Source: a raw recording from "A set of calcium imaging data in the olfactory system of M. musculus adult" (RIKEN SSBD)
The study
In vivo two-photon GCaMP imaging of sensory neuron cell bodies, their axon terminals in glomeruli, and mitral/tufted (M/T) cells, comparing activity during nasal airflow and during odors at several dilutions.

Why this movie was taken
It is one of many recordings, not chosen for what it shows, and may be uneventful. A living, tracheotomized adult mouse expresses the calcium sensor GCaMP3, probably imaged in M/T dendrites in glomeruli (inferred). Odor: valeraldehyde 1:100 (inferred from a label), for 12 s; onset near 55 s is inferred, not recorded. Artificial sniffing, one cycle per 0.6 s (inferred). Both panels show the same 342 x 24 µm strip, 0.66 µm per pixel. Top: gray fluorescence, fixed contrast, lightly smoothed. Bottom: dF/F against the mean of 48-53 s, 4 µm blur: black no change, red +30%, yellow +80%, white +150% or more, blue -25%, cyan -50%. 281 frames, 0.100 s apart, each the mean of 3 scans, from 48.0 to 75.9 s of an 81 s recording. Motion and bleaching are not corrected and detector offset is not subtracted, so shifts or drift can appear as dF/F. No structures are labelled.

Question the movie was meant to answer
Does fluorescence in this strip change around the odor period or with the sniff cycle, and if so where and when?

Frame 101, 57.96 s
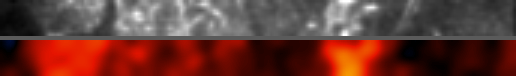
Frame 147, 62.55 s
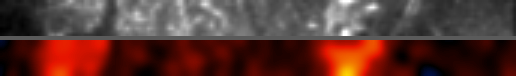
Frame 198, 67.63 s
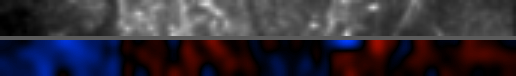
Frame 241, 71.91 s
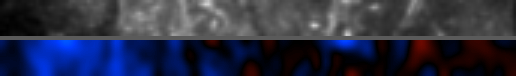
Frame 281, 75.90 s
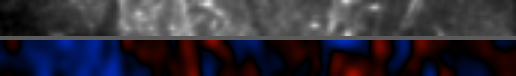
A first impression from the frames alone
A strongly odor-excited glomerulus drops below its pre-odor level at odor end, stays there for over 8 s, and responds less to airflow. Frames show the dim-end patch going from excited at 66.33 s to clearly below baseline at 67.63 s, and it stays low in every later panel. The brighter patch still rises above baseline (70.32, 71.12 s). Earlier measurements put the patch 10-20% low, with its sniff swing down from about 13% to 8%, while the neighbour keeps 9-10% of 12%. The drop recurs at odor end in three other valeraldehyde trials. The deficit holds a plateau rather than sloping, so bleaching fits poorly. The wedge was driven harder but only returns to about baseline, so the aftereffect does not simply scale with excitation. Inference: receptor axons adapted to odor may also have lost airflow responsiveness, or presynaptic or periglomerular inhibition may persist in this glomerulus.

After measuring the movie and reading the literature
After odor ends, one glomerulus stays quiet
When a 12-second smell ends, one smell-excited patch of a mouse's olfactory bulb falls about 20-25% below its earlier brightness on the image used, stays low for at least 8 seconds and pulses only about 55% as strongly with airflow, in 4 of 4 recordings of the same spot, while its neighbour changes much less.

What cannot be tested comes first: there is no odorless trial, calcium-insensitive channel, airflow-off period or axon-terminal recording, and the source paper could not be opened. The four recordings are one patch in one field, so this is one glomerulus-like patch repeated, not four.

Seen: a glomerulus is where axons of one receptor type meet mitral/tufted dendrites. Each artificial sniff makes this strip pulse, and valeraldehyde adds a large rise in two of three main patches. When the odor ends, the patch at the dim end falls to 0.75-0.80 of its pre-odor level in 4 of 4 trials; in each, 13 of 13 post-odor cycles lie below the lowest pre-odor cycle. Its sniff swing falls to 0.54-0.58. The fall begins at 67.5-68.2 s and in the main movie does not slope. The supplied dF/F panel shows a smaller drop. The neighbour stays at 0.94-1.03 but also loses about a quarter of its swing in three of four trials. The wedge, driven harder in 4 of 4, ends near baseline in two and 8-10% low in two, so the first reader's contrast holds only partly.

Not motion: a still image displaced by the measured motion changes the patch by at most 5.4%, and by nothing once registered. Averaging three scans cannot remove swing only after odor. Focus, tilt or vessel change is harder to dismiss. Trials 22 and 23 show a left-to-right gradient, and the right end of 22 brightens by 17%. Against it, swing falls more than mean, which pure dimming could give only if about half of the patch's light were inert, and the change steps across the dark gap in 4 of 4.

Untested: the cause. Loss of drive by adapted receptor neurons, which use shared transduction for odor and airflow (established knowledge), is the most economical account, at about 52%. Lasting local inhibition would look the same. I first argued that undershoot depth follows airflow drive along the strip. Leaving out the patch weakens that to r between -0.09 and -0.71, and position along the strip does as well, so I withdraw it as a rule.

Known: suppression of odor-excited mitral/tufted glomeruli for seconds after odor is already in print (PMC13066794). What may be left as new is the accompanying loss of airflow swing in this one patch. A repeatable post-odor deficit, a new case of a known kind, with optical contribution not fully excluded.

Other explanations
1) Persistent presynaptic, periglomerular or M/T-intrinsic suppression (about 25%). For: OFF suppression of odor-excited M/T glomeruli is in print (PMC13066794), which argues that adaptation alone is insufficient. Against: nothing here tests it.
2) Axial drift, tilt or vessel dilation beside the gap, hidden during the odor and exposed at offset (about 17% as main cause; may contribute). For: left-to-right gradient in 22 and 23 (far left of patch -0.31 and -0.27 against -0.19 and -0.15 near the gap); right end +17% in 22; image similarity drifts down; drop equal over bright and dim pixels in main and 24 (0.203/0.203, 0.192/0.191). Against: step at the gap 4/4; swing falls more than mean; in-plane shifts differ between trials while the drop does not. A large unresponsive out-of-focus background could still mimic it.
3) Weaker artificial airflow after odor (about 3% alone): the neighbour keeps 0.76-1.03 of its swing; a shared loss of up to about 24% is possible in 3 of 4 trials.
4) In-plane motion (under 2%): at most -5.4%, 0% after registration.
5) Bleaching (under 2%): patch-specific, starts at offset, no slope in main.

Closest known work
Nearest opened: PMC13066794 (opened in passages). Two-photon GCaMP6f of M/T dendrites in glomeruli of awake mice; odor-excited glomeruli are suppressed after odor for seconds or more. Same: sign, layer, duration. Left as new: the loss of sniff-locked airflow swing in the same patch, for which no passage read gave a measurement. Differs: awake, 5 s odor, other odors.
PMC13116878 (opened in passages): basal glomerular calcium depends partly on nasal airflow; no short post-odor drop in the passages read.
PMC4585128 (opened with a keyword search that had no match; abstract only): after 30 s odor, later ODOR responses fall, attributed to peripheral input; odor probe, not airflow.
PMC4672005 (opened in passages): M/T odor adaptation; no post-offset airflow test seen.
PMC7378796 (opened in passages): sniff locking; no such effect seen.
Patterson, Lagier and Carleton 2013 ('odor afterimage'): title seen in a reference list only, not opened.

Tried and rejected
In-plane motion: surrogate movies, rejected. Bleaching: rejected. Pure optical scaling: disfavoured by the pedestal test, not excluded. Rule that undershoot follows airflow swing, or swing x odor, along the strip: fails without the dim patch and is confounded with x position; the first version of this report relied on it. Rule that undershoot follows odor rise: also weak without the patch (-0.60/-0.07/-0.09/-0.41). Pre-odor drift: dim-patch slopes -0.022/+0.011/+0.027/+0.021 per s over 6 s, inconsistent in sign and not explaining a step at offset, but the baseline is short. Dark-gap width as a vessel test: usable only in main (12.71 to 12.82 px) and 24 (9.55 to 10.09 px); fit failed in 22 and 23, inconclusive (first attempt crashed). Sniff-phase shift of patch against neighbour: -8 to -6, -5 to +1, -12 to -9, -6 to +10 degrees, no consistent change.
DATA PROCESSING: averaging three scans gives 6 samples per cycle, the same before and after, so it cannot create the loss of swing. The 48-53 s reference sets the zero but not the step at offset. Fixed contrast and unknown black level alter depth, not the sign. The excerpt ends at 75.9 s, so recovery is unknown, and omits 0-48 s, so earlier stimuli are unknown.

